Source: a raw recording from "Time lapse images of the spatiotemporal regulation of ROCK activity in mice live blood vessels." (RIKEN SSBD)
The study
Subcutaneous arterioles of living mice were imaged by two-photon microscopy before and after focal laser ablation. Mice expressed a FRET biosensor for ROCK, ERK or PKA, or a calcium sensor in smooth muscle; some were given fasudil, hexamethonium, atropine or PBS.

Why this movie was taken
It is one control-group recording with the ROCK sensor. Top: total sensor fluorescence (grey; structure, not activity). Bottom: FRET/CFP ratio over its baseline median, blue 0.8, green 1.05, red 1.3 (higher means more ROCK activity); dim where signal is weak, grey where a detector saturated. Channel identities are inferred. One optical plane, 145 x 36 µm, 0.284 µm per pixel; 37 frames, 5.01 s apart, 0 to 180 s. Frames 1-10 are baseline; 11-12 are black (no images). Ablation is inferred to fall in this pause and was not imaged; imaging resumes at frame 13 (60 s). Saved target spot, presumably the ablation site: 47% across, 72% down the field. Spatially smoothed, no motion or focus correction. The sensor is in many cell types; ratios are uncalibrated, can shift with focus, and are unreliable in burned tissue and flowing blood. Oblique streaks in the lumen are probably moving blood cells.

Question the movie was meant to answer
Do the vessel's shape and ROCK sensor ratio change after focal laser ablation, and if so where and when?

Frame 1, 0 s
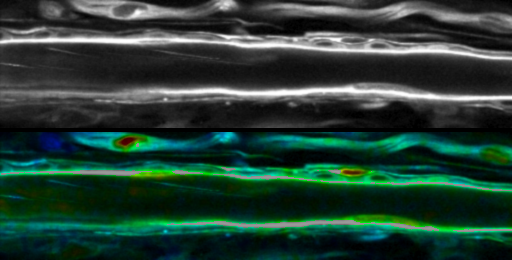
This is a living arteriole cut lengthwise, with blood flowing between two walls about 12 to 14 µm apart. Endothelium lines the lumen, smooth muscle wraps around it, and connective-tissue cells lie outside. The thin, bright line on each side is probably endothelium tightly apposed to muscle, which one plane cannot separate. The low swelling into the lumen on the lower wall is probably an endothelial cell body. The rounded profiles outside the upper wall are probably muscle or adventitial cells, some with sensor-poor nuclei.

Arterioles set local flow by changing muscle tone. In smooth muscle generally, calcium activates myosin light-chain kinase, while RhoA-driven ROCK inhibits myosin phosphatase, so contraction is sustained. The experiment asks whether a focal burn, apparently aimed at the lower wall near mid-field, engages ROCK and narrows the vessel, as would help limit bleeding.

For now the vessel is intact: both walls are continuous, the lumen is open without a local constriction, and streaks fit moving blood cells. The sensor ratio lies near its baseline across most of the wall, which sets a reference but not absolute ROCK activity. The few high patches, one over a dim nucleus-like area above the vessel, predate injury and may reflect weak signal or cell differences. The brightest wall is saturated and cannot be read.

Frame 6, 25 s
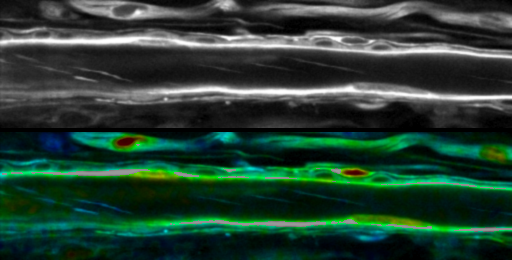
The arteriole is still in its resting state: it carries blood at a steady calibre and shows no sign of contraction. Both walls stay continuous and about the same distance apart. The upper wall's contour shifts slightly between frames, which fits pulse, breathing or focus rather than muscle shortening.

Blood keeps moving, because fresh streaks replace the old ones in every frame. At 15 s several cells appear as short blobs instead of long streaks, then streaks return. Flow probably slowed briefly as those lines were scanned, as in the slow part of a heartbeat, but five-second sampling cannot resolve the rhythm.

The sensor gives no wall-wide ROCK rise. The ratio in the lower-wall endothelial swelling and the outer cells edges up unevenly, too little to separate from focus drift. The two strongest patches, both over nucleus-like areas, persist throughout, so they are not random noise, though a consistent weak-signal bias could still explain them. This drift sets how large a post-injury change must be.

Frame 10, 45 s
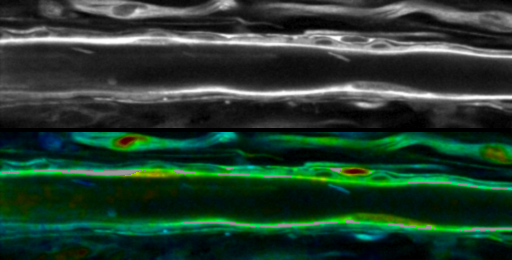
The arteriole ends its baseline at rest: both walls are intact, calibre is unchanged, and no segment shows sustained constriction. The walls bend slightly from frame to frame and largely recover, as expected from pulse or tissue movement rather than muscle shortening.

Blood still flows, but the speed captured in each scan varies. Cells draw long streaks at 30 s, compact zigzags at 40 s and short streaks at 45 s. The three zigzags lie at nearly the same depth below the upper wall, so they were scanned at nearly the same instant. That fits a brief slow phase of the heartbeat, although slower flow near the wall probably contributes.

The endothelial swelling's ratio has levelled off at about 1.1, and muscle in the upper wall changes by only 1 to 3%. The elongated connective-tissue cells outside behave differently: their ratio climbs steadily, by about 6% over the 45 s. No injury has occurred, so this is probably bleaching or focus drift, though slow changes in the cells cannot be excluded. Nothing here indicates vessel-wide ROCK activation. A response to injury would have to outrun this upward drift, or be organised around the burn.

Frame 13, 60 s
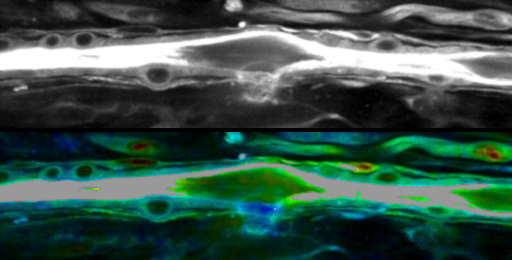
The arteriole has constricted on both sides of the burn within the roughly 15 s pause. The scan direction is unrecorded, so upstream and downstream cannot be assigned, but in both directions the wide lumen has shrunk to narrow slits inside a saturated band. Only the injured segment, and partly the far right end, stays open. Muscle beside the burn probably contracted, while the injured segment was either disabled or still held open by trapped blood. The burn is already a rough mass about 11 µm wide in the lower wall, reaching beyond it, with a faint dome swelling into the lumen, perhaps coagulated tissue or the first platelets.

The dimmer layer outside the band has thickened and shows round nuclei, as expected of circular muscle cells cut across and bunched by shortening. The bright inner line is therefore probably mostly endothelium, now crowded and folded. A shifted focal plane contributes but cannot easily explain narrowing on both sides.

Readable muscle shows no ROCK rise; it reads level or a few percent lower, but outer cells fall by about 6% too, so optics or focus probably explain the drop. Such fast onset fits calcium-driven contraction, which this sensor cannot test. The endothelium is saturated, and the burn's low ratio is unreliable. High ratios appear over another dim nucleus, strengthening the bias explanation. Flow cannot be judged from one frame.

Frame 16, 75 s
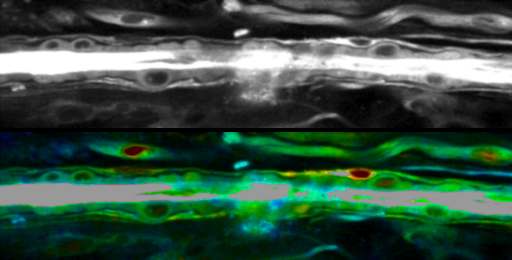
The arteriole now closes the segment that was still open at the burn. Its lumen collapses between 60 and 65 s, and the opposite wall pulls inward by about 4 µm, leaving a dark gap beneath the tissue outside. The far-right lumen narrows more slowly and is almost shut by 75 s, so constriction spreads or completes along the vessel.

Rounded profiles now bulge in the thickened wall opposite the burn, as expected of shortened muscle. Muscle on that far side therefore probably contracts, perhaps once trapped blood has drained. Lost pressure could add passive collapse, and focus may contribute. No clear bleeding or moving blood cells appear, so flow has probably become very low.

Readable muscle drifts from slightly low ratios back to around baseline, with higher patches along thin outer layers. This may be early ROCK recovery or activation, but it lags the narrowing, remains modest, and is matched by cells outside the vessel. The burn's own ratio also climbs, from about 0.9 to near baseline, while its image blurs; focus or overlapping tissue explains that more simply than ROCK. The endothelium is still saturated.

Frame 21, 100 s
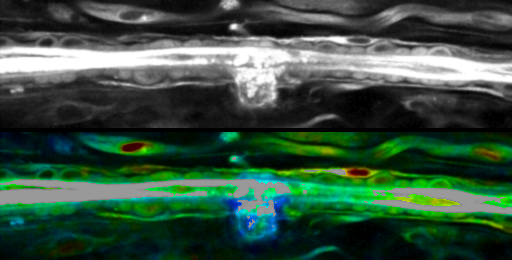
The arteriole stays clamped while the mass at the burn fills in and looks more like a plug. It has kept the width it had at 60 s, about 11 to 12 µm, but between 75 and 95 s it brightens by about 40% and bright clumps crowd inside a cup-shaped rim. Platelets and trapped blood cells probably pack a pocket in the damaged wall, but heat-coagulated tissue could look the same. Its low ratio therefore cannot be read as ROCK inhibition.

The muscle layer remains thick, and rows of rounded profiles support contracted circular muscle cut across. The plane also shifts, since the large nucleus in the lower wall fades into these profiles, so the rim's reappearance and some of the filling are probably optical. The saturated inner band separates into strands around thin, dimmer slits, fitting folded endothelium around a nearly closed lumen rather than clear reopening. No moving blood cells appear.

Muscle in the upper wall rises slightly on both sides of the burn, from about 0.94 to 1.00 at 60 s to 1.00 to 1.06 at 100 s. Outer cells rise as much, so this may be drift, and it follows the constriction rather than leading it. Muscle facing the burn does not join in; it slips from about 0.98 to 0.95, through local damage, signal from the plug, or a real local difference.

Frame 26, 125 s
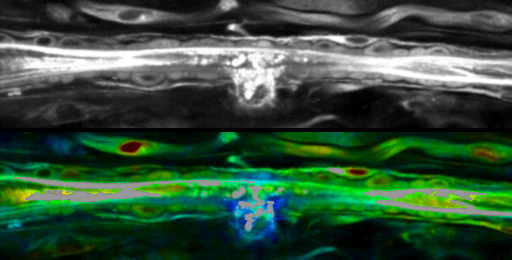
The arteriole stays mostly constricted, but the lumen at the far-left end partly reopens. Between 100 and 105 s the upper wall there lifts by about 2 µm, separating from a bright, frayed core. This gap persists unevenly, while the rest of the lumen stays narrow. Pressure from blood in that segment or slight muscle relaxation could open it, but a focus change could also expose it. The core reads high, about 1.15. Folded endothelium grazed by the plane is therefore a likely identity, although packed blood cells cannot be excluded and its edge of saturation makes the value unsafe.

The plug keeps its size and place but looks more like a rim enclosing clumps and a dark pocket. Bead-like bodies line the lumen beside it, perhaps platelets or endothelial fragments. No clear flow streaks return.

Muscle beside the burn now mostly reads slightly above baseline on both sides, up to about 1.08. A modest, delayed ROCK rise could help maintain tone, although outer cells read equally high and drift or focus remains an alternative. Muscle facing the burn moves the other way, to about 0.91. A field-wide drift cannot produce opposite changes, but heat damage or stray signal from the plug could.

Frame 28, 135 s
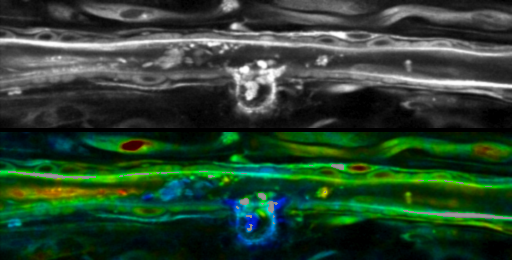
The arteriole reopens abruptly. A dark lumen first appears beside and above the burn by 130 s, then extends to the right end by 135 s, where the walls stand about 9 to 10 µm apart. The left end remains partly filled. The muscle layer thins and its profiles flatten, while the saturated band resolves into thin wall lines, as expected when folded endothelium spreads. Nearby outer cells barely move, so focus alone is an unlikely cause. Returning pressure probably forced the lumen open as muscle yielded or relaxed.

The plug remains seated, its clumped cap projecting into the lumen. Loose bodies and a low-ratio aggregate now lie in the lumen, perhaps dislodged platelets or damaged cells. Without clear long streaks, brisk flow is unproven.

Muscle beside the burn stays slightly above baseline, so reopening does not require a visible fall in ROCK activity. The right wall's inner line, mostly endothelium, becomes readable again at about 1.08, some 8% above its resting value, but outer cells have risen too. Muscle facing the burn still reads low, near 0.90. The left core's high ratio lies within the lumen and cannot be assigned to muscle.

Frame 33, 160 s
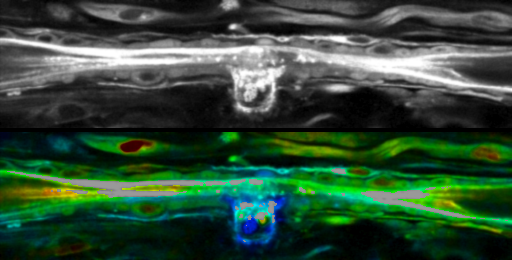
The arteriole clamps down a second time, one side after the other. The left segment narrows from about 145 s, eases slightly at 155 s, then tightens. The right lumen stays open until 155 s and pinches shut by 160 s. Both far ends stay open as wedges about 9 to 11 µm wide, although the left one is partly filled, so the spasm is centred on the burn rather than spread evenly. Rounded muscle profiles bulge again while nearby outer cells stay put, favouring renewed contraction over focus, although falling pressure could add passive collapse. Closure within about five seconds fits a calcium-driven spasm.

The low-ratio aggregate starts toward the burn by 140 s, before the left side narrows, and advances at roughly 1 µm per second. By 155 to 160 s similar material fills the lumen above the plug. A weak current probably carries platelets or damaged cells there, and contraction may then squeeze them in, perhaps helping to seal the wall. The loose bodies on the right barely move from 135 to 155 s, so the reopening probably did not restore brisk flow.

Muscle beside the burn stays near 1.02 to 1.08, so no clear ROCK rise precedes this closure. While the right lumen is open its endothelial line is readable and steady at about 1.09, no guide to the coming pinch. Muscle facing the burn remains low at about 0.89.

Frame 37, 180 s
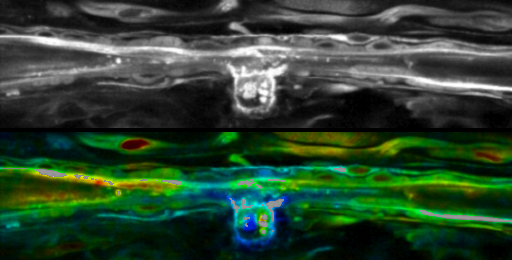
The arteriole relaxes out of its second clamp, so constriction after this burn comes and goes. Both pinches hold through 170 s, with the far ends open. The right lumen then opens partly toward the burn by 175 s, and the left follows by 180 s. The right end is then about 9 to 10 µm wide, while the left tapers from about 13 µm at its far end to about 6 µm nearer the burn. The plug has a similar rim at 160 and 180 s, so focus alone is unlikely to explain the reopening, although its blurring in between shows the plane moved. Returning pressure or falling muscle calcium probably spreads the walls.

The lumen above the burn stays narrow and filled with material like the earlier aggregate, probably platelets or damaged cells. The plug remains seated, and no clear flow streaks return, so vessel reopening need not mean restored flow.

The left upper wall's inner line now reads about 1.14 to 1.16. Parts of it were readable at about 1.07 at 135 to 145 s, so newly readable signal is not the whole explanation; spill from the high-ratio core could be. Muscle beside the burn stays 3 to 10% above rest, no more than outer cells, whereas muscle facing the burn reads about 0.88. Calibre changes strongly and repeatedly without a wall-wide ROCK change to match; a local difference around the burn remains possible.

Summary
An arteriole sets local flow through smooth-muscle tone: calcium drives contraction, and ROCK sustains it by inhibiting myosin phosphatase [PMC12650322]. From 0 to 45 s this vessel carried blood between intact walls about 12 to 14 µm apart. By 60 s, after the unimaged ablation, it had narrowed on both sides of the burn, and its outer layer had thickened around rounded profiles, probably shortened circular muscle. The burned segment closed by 65 s and the far right was nearly shut by 75 s. A mass about 11 µm wide marked the burn from 60 s and brightened and filled with clumps between 75 and 95 s, probably platelets, trapped blood cells or coagulated tissue, with focus adding to the change. The left end partly reopened by 105 s and most of the lumen by 130 to 135 s. The vessel clamped again beside the burn between 145 and 160 s, with both far ends open, then reopened partly at 175 to 180 s. Clear flow streaks never returned. Returning pressure and muscle relaxation probably both contributed to reopening.

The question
The movie answers this partly. Shape changes clearly: compare 45 s with 60 to 100 s (constriction), 135 s (reopening), 160 s (second clamp) and 180 s (outer segments open, burn segment narrow). The ROCK answer is unclear. Muscle beside the burn shows no rise at 60 s, when the vessel is already narrow, and by 100 to 180 s mostly reads 3 to 10% above rest. The right endothelial line reads about 9% above rest when it is readable. Cells outside the vessel rise as much and began rising before the burn, at about 1% per 10 s both before and after it, so drift or focus cannot be excluded. Muscle facing the burn instead falls, from about 0.98 to 0.88. The burn reads low at 60 s and from 80 s, near baseline while blurred between; heat damage makes it unreliable. Saturation hides the inner wall during constriction. Without a sham recording, one movie cannot establish ROCK's role.

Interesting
1. The arteriole constricts repeatedly, and its two sides reopen and close at different times. Muscle groups may cycle through calcium-driven spasms while pressure forces the lumen open; in awake mice, ear arterioles narrow rhythmically with muscle calcium [PMC4188025]. The calibre cycles are fairly certain; the cause is not. Imaging muscle calcium in three dimensions with upstream pressure or flow would test it.

2. The plug keeps its place while the lumen opens and closes, and low-ratio material drifts to the space above it, starting before the second clamp. Residual flow may bring platelets and constriction may pack them against the wound. The plug's persistence is clear, but its composition is a guess. Platelet and fibrin labels, with platelet depletion, would test this.

3. Muscle facing the burn reads progressively lower while muscle on either side reads slightly higher; two other control recordings also show low readings there. Damage may lower the sensor ratio across the lumen, stray light from the plug may mimic this, or ROCK may really differ locally. The contrast is fairly certain, its meaning is not. A non-responsive sensor, fasudil, and burns of graded strength would separate these.

